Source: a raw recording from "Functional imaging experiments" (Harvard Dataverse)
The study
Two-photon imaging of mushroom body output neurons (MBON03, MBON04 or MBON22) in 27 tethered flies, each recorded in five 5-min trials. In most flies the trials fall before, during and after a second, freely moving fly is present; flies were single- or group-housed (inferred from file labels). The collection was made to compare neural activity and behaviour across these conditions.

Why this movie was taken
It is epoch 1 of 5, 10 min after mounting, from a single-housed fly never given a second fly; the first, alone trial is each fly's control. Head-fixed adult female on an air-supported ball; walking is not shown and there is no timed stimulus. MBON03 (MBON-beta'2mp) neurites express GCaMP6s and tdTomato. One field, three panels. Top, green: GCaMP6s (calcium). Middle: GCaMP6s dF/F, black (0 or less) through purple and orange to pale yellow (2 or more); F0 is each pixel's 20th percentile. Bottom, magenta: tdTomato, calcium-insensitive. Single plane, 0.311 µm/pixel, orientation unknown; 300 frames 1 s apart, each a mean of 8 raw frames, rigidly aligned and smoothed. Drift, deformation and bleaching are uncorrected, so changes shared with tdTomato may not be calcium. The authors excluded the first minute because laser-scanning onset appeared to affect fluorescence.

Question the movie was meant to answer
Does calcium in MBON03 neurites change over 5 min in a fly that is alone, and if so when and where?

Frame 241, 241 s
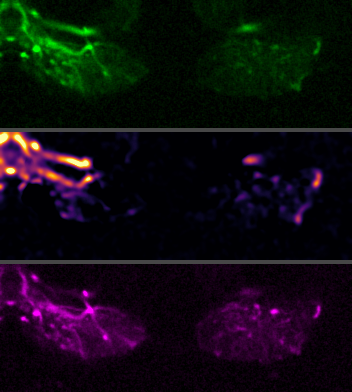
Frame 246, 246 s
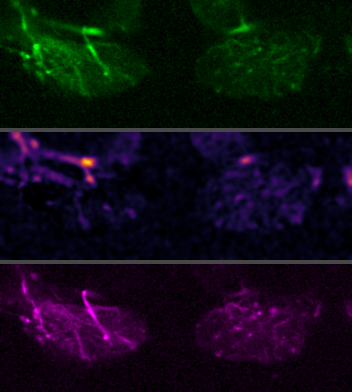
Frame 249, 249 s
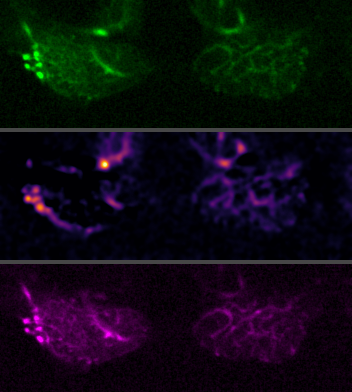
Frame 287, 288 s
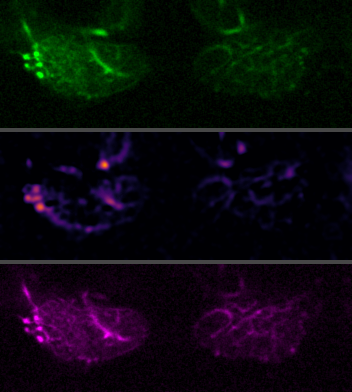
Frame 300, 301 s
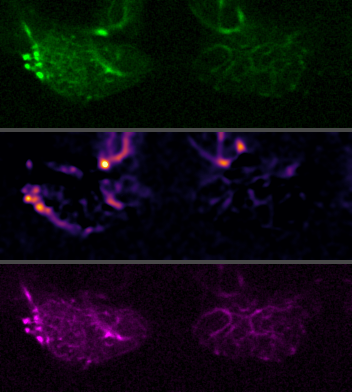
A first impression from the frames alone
Outer neurites and meshwork uncouple at nearly the same brain position. Seen: the tdTomato patterns at 265, 288 and 301 s are closely alike (loop and cluster in view). At 265 and 288 s both the outer neurites and the looped meshwork are low. At 292 s both are raised. At 301 s the outer pairs on both sides are bright while the looped meshwork is low again. One plane, nearly one position and two combinations make displacement a weaker explanation than elsewhere in the movie. Established: MBON03's main axon stays on the dendrite side and a minor branch serves the other side. Inference: if the outer neurites are output zones, their calcium may be set partly by presynaptic input and not only by spikes from the dendrite. Otherwise they belong to other labelled cells.

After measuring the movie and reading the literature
Outer fibres sometimes fluctuate apart from the meshwork
In one fly, calcium in fibres above two brain arbors usually rose and fell with calcium in the arbors; the mismatch reported at the end of this recording is modest and inconclusive, but in one of five recordings, the last, the two were only weakly related, for a reason these data cannot identify.

MBON03 has a dendritic meshwork in the tip of the beta' lobe and an axon outside it. The first reader noticed that neurites above the two arbors seemed to part company with the meshwork in the last 40 s, at nearly one brain position.

First, what is untested: no marker identifies the outer neurites, and they are too poor in tdTomato to report their own movement. The cause therefore stays open.

The frames are described fairly, but the conclusion is too strong. On the right, outer neurites and meshwork are both low at frames 264 and 287 and both high at 291. At 300 the meshwork is at 0.78 of its window mean while outer parts are 0.91-1.09. Yet right outer base and meshwork correlate at 0.78 across the window, and a divergence of this size occurs in 14-31% of 12-s intervals in 5 of 5 movies. The left outer neurites follow neither left meshwork nor the right outer base. Frames 287 and 300 also differ in position, though 291 and 300 less so.

The proposed refuter, local tdTomato, is weak. Outer red/green is 0.17-0.52 against 0.9-1.9 in the arbors, and red contains a green-following part everywhere. I therefore used the arbors' tdTomato pattern as position gauge. Even so, some right-spot green tracks corrected red (0.40-0.69 in epochs 5 and 1), so movement contributes.

With that gauge, outer and meshwork are coupled in 4 of 5 movies (right 0.71-0.95, left 0.54-0.92) and only weakly in 1 of 5, epoch 5 (0.17, 0.19; intervals touch zero), where outer left-right (0.68) and meshwork left-right (0.60) correlations persist. Position-matched pairs agree. Signal reliability is 0.84-0.90, and equally small right-side fluctuations in epochs 1-2 remain coupled (8 of 8 windows, at least 0.59); the left comparison overlaps. Coupling in epoch 5 is uneven, -0.48 to 0.49 by 40-s block. This suggests two partly separate signals, in one fly.

I favour another labelled cell contributing to the outer neurites (about 40%): the red/green difference suggests it, and MB002B is known to label additional MBONs depending on reporter site, although the driver here is unstated. Strong coupling elsewhere argues against it. Local control of MBON03's own axon is possible, since MBONs contact one another axo-axonally, but odour responses in this cell's dendrites and boutons were read as propagation.

Averaging and smoothing would not create this, but alignment on the arbors in a single plane could. No source paper was found. The practical point is that tdTomato is a poor motion control outside the arbors, and masks pooling both regions could mix signals.

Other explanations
1) Same cell, axon calcium partly set locally (the first reader's idea), about 20%.
FOR: contacts between typical MBONs outside the lobes are almost exclusively axo-axonal.
AGAINST: nothing here shows these neurites are MBON03 axons; Owald et al. saw odour responses in dendrites and boutons and inferred propagation.

2) Focal shift or deformation, about 30% as the main cause of the epoch 1 pattern; less likely, but not excluded, for epoch 5.
FOR: 287 and 300 differ in position. In epoch 5 position PCs explain 51-52% of left-arc and right-spot variance, and the right spot's bleed-corrected red still correlates 0.40 with its green (0.69 in epoch 1). Outer tissue moving together could give left-right agreement.
AGAINST: epoch 5 position-matched pairs give outer-mesh 0.14 and 0.07 but outer left-right 0.66 and mesh left-right 0.51. Adding bleed-corrected own red leaves outer-mesh r unchanged (0.17 and 0.14). Position predicts held-out epoch 1 blocks badly (cross-validated R2 below 0).

3) Different kinetics or lag, about 10%.
FOR: slower-looking outer decay near frames 253-258 (by eye, a check plot).
AGAINST: peak at lag 0 in epochs 1 and 5; epoch 5 peak only 0.31.

4) Noise, low amplitude, processing or display. Pure noise is unlikely: epoch 5 reliabilities are 0.84-0.90. Amplitude: fluctuations are smaller in epoch 5, but 8 of 8 similarly small 60-s right-side windows in epochs 1-2 had r of at least 0.59, against at most 0.44 in 13 of 13 epoch 5 windows (overlapping windows; none available in epochs 3-4). On the left the ranges overlap (one epoch 1 window 0.22), so amplitude is not excluded there. Averaging 8 frames to 1 s, rigid alignment and smoothing cannot by themselves make two regions differ in opposite directions, but alignment on the arbors can leave the outer tissue misregistered, and a single plane can produce apparent divergence. The dF/F panel (percentile F0 plus floor) exaggerates contrast; I measured green and red instead. Excerpting matters: choosing frames 264, 287, 291 and 300 makes an ordinary divergence look special.

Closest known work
Nearest: PMC4416108 (Owald 2015; opened by passages). Same cell type; odour-evoked GCaMP in M4beta' dendrites and in presynaptic boutons, read as propagation from dendrite to release site. Differs: odour-driven, and no spontaneous uncoupling in the passages read. What is left as new: weak outer-mesh coupling without a stimulus in 1 of 5 recordings of one fly, if the outer neurites are MBON03 and not moving.

PMC4273437 (Aso 2014; opened by passages): MBON-beta'2mp dendrite in contralateral beta'2mp, main axon to CRE/SMP on the dendrite's side, minor axon ipsilateral. MB002B labels additional MBONs with some reporter sites. Anatomy only; makes the other-cell explanation plausible.

PMC7909955 (Li 2020; opened by passages): typical MBONs contact each other almost only axo-axonally outside the lobes; MBON11 contacts the edge of the MBON03 dendrite. Possible wiring basis; no activity.

PMC6664352 (review of calcium in soma, axon, dendrite): abstract only, not opened.

PMC7582864 (social attraction and mushroom body): abstract only, not opened. Different neurons and question.

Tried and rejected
- Outer tdTomato as motion control: own red alone explains R2 0.67-0.73 of the right outer signal, against my reading. Not relied on, because red follows green in all regions after position and time are removed, probably bleed-through. The coefficient is an estimate; for the left arc corrected red is meaningless.
- Left cluster as an 'outer neurite': near constant and partly saturated.
- Frames 264-300 as specially uncoupled: rejected on the right (r=0.78; last 40-s block 0.69 partial). On the left, 3 of 6 blocks of this movie fall below 0.3, including the last (-0.01), so weak left coupling is real but not special to this window.
- Epoch 5 as uniformly uncoupled: rejected. Partial r is below 0.3 in 3 of 6 right and 4 of 6 left 40-s blocks, ranging -0.48 to 0.49. Low blocks also occur on the left in epochs 2 (2 of 6) and 4 (1 of 6) and on the right in epoch 4 (1 of 6).
- My frame examples 115 versus 125 and 210 in epoch 5: dropped, because they are not position-matched (distance percentiles 0.90 and 0.73). Frames 181 and 281 are (0.01): log change outer -0.51, mesh +0.47. That pair was selected as the extreme.
- ROI placement: shifted epoch 5 boxes give 0.18-0.22, whole right ring 0.14.
- Gradual loss of coupling over hours: not supported; epoch 3 is the most coupled.

